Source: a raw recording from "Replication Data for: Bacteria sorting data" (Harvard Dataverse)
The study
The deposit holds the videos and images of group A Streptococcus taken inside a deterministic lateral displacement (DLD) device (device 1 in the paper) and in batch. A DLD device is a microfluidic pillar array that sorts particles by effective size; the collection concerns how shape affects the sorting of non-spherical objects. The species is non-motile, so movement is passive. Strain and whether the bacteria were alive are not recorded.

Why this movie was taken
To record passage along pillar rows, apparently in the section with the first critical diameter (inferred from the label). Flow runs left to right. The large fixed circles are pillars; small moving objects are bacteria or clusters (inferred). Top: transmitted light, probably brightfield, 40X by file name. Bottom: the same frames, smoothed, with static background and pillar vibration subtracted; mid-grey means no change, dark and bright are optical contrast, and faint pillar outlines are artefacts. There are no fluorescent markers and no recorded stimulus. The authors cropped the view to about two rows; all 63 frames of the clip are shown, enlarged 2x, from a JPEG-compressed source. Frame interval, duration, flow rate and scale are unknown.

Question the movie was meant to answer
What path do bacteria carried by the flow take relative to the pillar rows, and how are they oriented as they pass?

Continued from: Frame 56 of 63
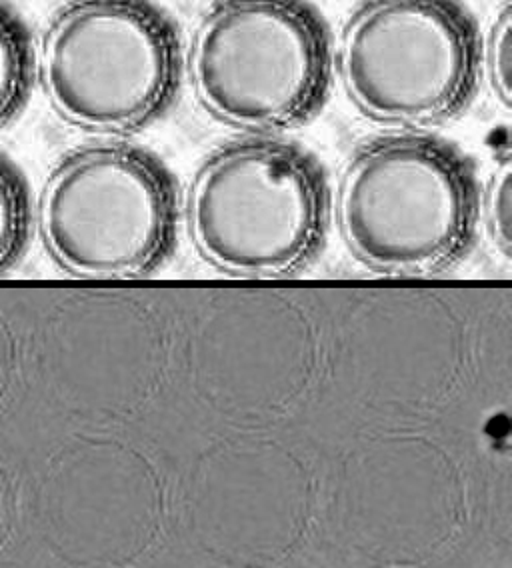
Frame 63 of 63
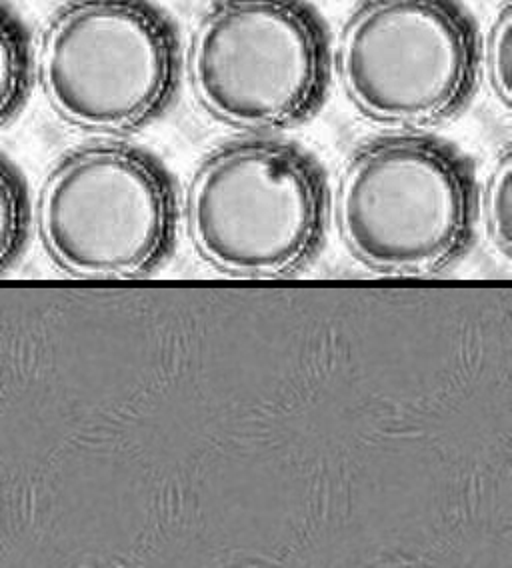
The flow carries the bacterial unit out of view within about three frames, still in the same lane and with no sign of stalling. The small end stays just below the large one until the edge cuts them off, so the pair leaves nearly crosswise and apparently still joined. How it meets the fourth lower pillar goes unseen.

The lane is then empty: no detached coccus remains on the pillars the unit passed, and no other bacterium follows. The stationary clump on the second lower pillar is unchanged, so passing flow did not dislodge it.

Overall, this one unit stayed above three successive lower pillars and made about one full turn, aligning in some gaps but crossing others while tipping. Its width toward the pillars therefore kept changing, probably because shear near the walls turned it: it turned fastest at the gaps, where it also moved twice as fast, and slowly or not at all in the open spaces. Its net shift along with the rising row after the third pillar fits bumping, but without clear contact, a recorded flow direction or a known zigzag period, a long stretch between zigzags remains possible.

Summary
Group A Streptococcus cannot swim, so the flow moves its cells, and cocci that remain joined after division travel and rotate as one body. Here one unit, probably a short uneven chain or small clump, enters at frames 1–5 lying across the flow. Near the first lower pillar it turns (frames 8–16), then travels lengthwise through the next open space (frames 19–22). It tips past alignment at the second lower pillar, swings quickly over its crest (frames 28–31) and stands nearly crosswise with its ends exchanged by frame 33. It aligns again entering the third gap (frame 44), tips over, and regains roughly its entry posture by frame 54. This amounts to about one full turn over three pillars, in one sense wherever the axis can be read. Slower fluid beside the pillar walls probably drives the turning, with stretching flow aiding alignment in the gaps. The unit moves about twice as fast in each gap as in the open spaces and never stalls. It leaves soon after frame 56; by frame 63 the lane is empty. Real times are unknown.

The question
The movie answers this partly. The path is clear for one unit: it stays in the lane above three successive lower pillars, rising at each and dipping after it, without entering the openings between them (frames 5–56). Its orientation is not fixed: it is crosswise at entry (frame 5), nearly lengthwise leaving the first gap (frame 16), compact and nearly crosswise past the second crest (frame 31), lengthwise entering the third gap (frame 44), and nearly crosswise again at frame 54. The authors label the clip "displaced", and bumping fits the path: the rows rise slightly along the view, and after the third pillar the unit settles about a sixth of its length higher than in the two earlier open spaces (frame 53 against frames 5–36). That shift is small, no clear wall contact or sideways kick is visible, and the flow direction and zigzag period are not recorded. Three pillars may cover only part of one period, so a stretch between crossings remains possible, and one unit cannot represent the population.

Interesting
First, the large and small parts stay together through the full turn, including passage through three constrictions. They may share undivided septa or adhere by their surfaces; I am fairly sure they are joined, but not how. Membrane and cell-wall staining, or gentle sonication before loading, could distinguish these.

Second, rotation is uneven: fast turning is concentrated near the gaps, and alignment persists after the first pillar but is brief at the third. Unequal ends, rolling or distance from the wall could change each tumble. In other DLD work, orientation in the gap sets a non-spherical particle's effective size (PMC7770818), so such tumbling could alter sorting. I am moderately sure of the difference, less so of its cause, because tilt out of plane also shortens the outline. Tracking many units of known chain length at high speed, with focal stacks, would test it.

Third, the clump on the second lower pillar never moves, while the passing unit never sticks. It could be adherent bacteria or merely debris; confidence is low. DNA or species-specific antibody staining, then stepped flow rates, would identify it and measure its attachment.

